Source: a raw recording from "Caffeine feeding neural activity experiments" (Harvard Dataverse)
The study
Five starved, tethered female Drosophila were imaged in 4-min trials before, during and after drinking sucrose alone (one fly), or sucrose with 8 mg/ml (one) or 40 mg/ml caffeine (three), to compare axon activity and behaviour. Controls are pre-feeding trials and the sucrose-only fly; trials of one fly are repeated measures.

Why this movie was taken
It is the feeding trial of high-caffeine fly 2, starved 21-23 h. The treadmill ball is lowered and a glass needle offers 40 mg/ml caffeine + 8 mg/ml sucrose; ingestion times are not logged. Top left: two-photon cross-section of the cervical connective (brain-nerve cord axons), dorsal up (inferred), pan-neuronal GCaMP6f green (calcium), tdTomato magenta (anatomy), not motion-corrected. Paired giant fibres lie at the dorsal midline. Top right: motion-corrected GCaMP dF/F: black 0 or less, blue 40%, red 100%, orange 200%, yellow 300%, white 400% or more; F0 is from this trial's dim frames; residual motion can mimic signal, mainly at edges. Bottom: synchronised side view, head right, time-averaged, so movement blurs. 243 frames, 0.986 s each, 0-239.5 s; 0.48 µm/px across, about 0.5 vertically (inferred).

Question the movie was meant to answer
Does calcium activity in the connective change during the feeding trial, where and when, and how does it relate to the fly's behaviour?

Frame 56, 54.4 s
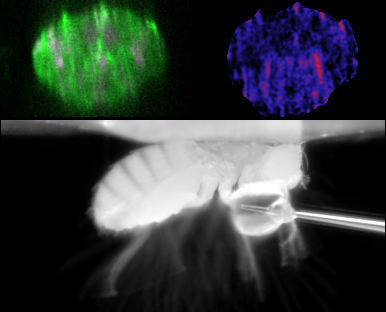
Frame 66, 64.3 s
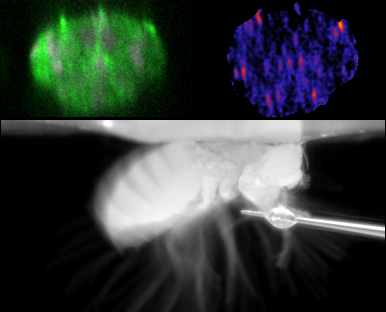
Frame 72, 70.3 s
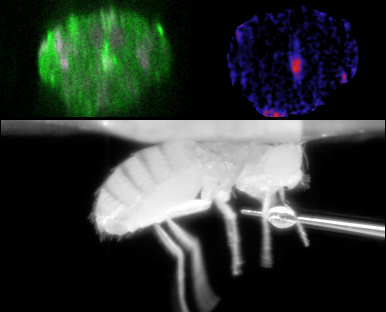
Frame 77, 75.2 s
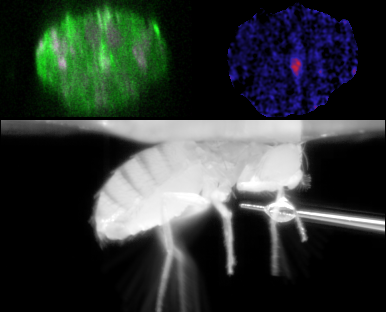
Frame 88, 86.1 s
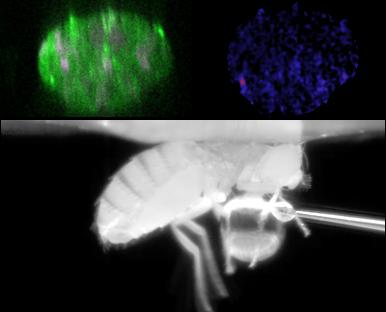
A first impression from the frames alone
An isolated midline core is active as the fly stops, before its first clear proboscis extension. Seen: one midline spot reaches about 100% dF/F at 70.3 s as the legs stop, peaks near 73 s, fades to half by 76-77 s and is dim by 84 s while most other axons are quiet. The first clear proboscis extension is at about 80 s. Earlier notes record that raw GCaMP rises without tdTomato. Inference: a halt or posture-holding descending command, foreleg taste or touch, or preparation to feed. The focus is well inside the section, so edge motion is unlikely.

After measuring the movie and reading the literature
Midline nerve bundle lights up at one halt
In one fly offered caffeinated sugar water, a small bundle in the middle of the neck nerve cord lit up for several seconds just as the legs stopped, but it did so at only one of that fly's nine stops in the recording, so it is not a simple stop signal and its cause is unknown.

The tests that would assign a cause could not be run: there is no ingestion log, no repeat, and the frames are too slow to order the events. The test that could be run for the first reader's leading idea, a halt command, came out against it: 1 of 9 stops in this movie carries the event and 0 of 5 other movies repeat it.

What is seen is a real transient. A starved fly struggling at a drop stopped at 70 s, and in that frame a midline spot in the neck connective went from 27% to 64% dF/F, peaked at 72.9 s, halved by about 76 s and had decayed to 18% at 84 s. In the unprocessed panel GCaMP rose 50% from frame 71 to 75 while tdTomato rose 11%. The step is over four times the largest elsewhere in the interior. Each frame averages 16 scans with binning and smoothing; this can merge neighbouring axons and hide sub-second order, but cannot create a focal GCaMP rise. Optic-flow registration behind the dF/F panel is not the source either, because the uncorrected panel shows it.

The framing needs narrowing. The core had already risen at 33, 40-48 and 62 s amid wider activity. A drop spanned head and needle from 38 s, and a translucent wedge, proboscis or liquid film, vanished as the core switched on. So it is not securely 'before first extension'. A later clear extension coincides with decay, not a rise. Foreleg contact alone does not explain it: the forelegs gripped the drop at 49-52 s while the core fell.

In the same fly before feeding, the same core rose weakly and slowly while a blur like repeated proboscis extension appeared with no needle present; section shift and a tdTomato rise weaken this. In two other flies a midline focus goes with movement, clearly in one and weakly in the other, and follows overall activity. The feeding trials of two other high-caffeine flies show only hits under half as strong, not scored for behaviour.

The source paper describes bulk activity only in the text read. The nearest known result is ascending neurons that integrate proboscis extensions; medial rest-encoding and grooming descending axons and feeding-specific halting are also published. What remains new is one isolated transient in one fly. A feeding- or mouthpart-related signal leads at about 30%, a movement-related axon follows at 25%, and the identity is unknown.

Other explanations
(a) Movement- or foreleg-related axon, with a last bout or slow tail, 25%. FOR: the core was active during struggling; the midline focus in two other flies goes with movement. AGAINST: it peaks 3 s into stillness and alone; homology unproved; the focus in those flies also tracks overall activity (rho 0.84 and 0.79), so it is not specific.
(b) Generic halt or posture-holding command, 8%. FOR: onset with this stop. AGAINST: 8 of 9 stillness onsets in this movie show flat or falling core, including 8.9, 49.3 and 85.7 s; in low-caffeine fly 1 the focus is 76% one frame after movement starts and 8% after stops (null 28 +/- 8). In high-caffeine fly 1 the same trend is weak (23% after starts, 11% after stops, null 18 +/- 3). A halt command used only in a feeding context is not excluded.
(c) Foreleg taste or touch, 7%. AGAINST: forelegs gripped the drop at 49-52 s with falling core, and stayed at the bead after the decay.
(d) Swallowing, satiety, gut or caffeine signal, 10%: ingestion not logged; untestable here.
(e) Motion, focus or display artefact, 3%: see the tdTomato control above.
(f) None of these, 17%.

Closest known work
Nearest: PMC10076225 (Chen et al. 2023; passages opened). Ascending neurons SS31232 with neurites at the T1 midline ramp over trains of proboscis extensions at rest. Same: neck-connective axons, slow dynamics; it resembles the weak pre-feed rise. Differs: the main event steps up within 1 s as contact between head and bead ends; axon position in a pan-neuronal section was not compared.
PMC9605690 (Aymanns et al. 2022; passages opened): rest-encoding descending axons lie medially near the giant fibres and laterally; a medial-ventral pair encodes head grooming. Same: medial axons tied to rest or head and foreleg actions. Differs: no feeding in the passages read; position match not tested.
PMC11446846 (Sapkal et al. 2024; passages opened): Foxglove brain neurons are used for halting in feeding, Brake ascending neurons for halting in grooming. Same: context-specific halting. Differs: no midline connective recording in the passages read.
PMC9411199 (opened): the source; bulk activity only.
Left as new: one isolated midline transient at a feeding-trial stop in one fly, of unknown identity.

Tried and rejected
TESTS RUN. tdTomato control: passed, with the 11% rise noted. Chance hot spot: +38 versus +8 points elsewhere. Generic halt code: failed at 8 of 9 onsets and in two movies. Sustained foreleg contact: failed. Repeats: in the central midline window a band-pass detector scores 69 here, at most 31 and 29 in the feeding trials of high-caffeine flies 3 and 1 and 18 in the same fly before feeding. It does find strong midline foci elsewhere (82 in low-caffeine fly 1). Weaker hits exceeding lateral signal occur in fly 3 (frames 1, 47, 106, 123) and fly 1 (frames 30-32); their behaviour was not scored.
TESTS NEEDED BUT NOT RUN. Proboscis and swallowing tracking; order of halt, withdrawal and calcium on unbinned 16-Hz data; the sucrose-only fly (not offered); position matching to identified axons; a shuffle test for the pre-feed correlation; repeated feeding trials. LIMITS: stillness uses an image-sharpness threshold, two of the nine onsets last one frame, and several come late when the core is quiet; midline foci in different flies may not be homologous.

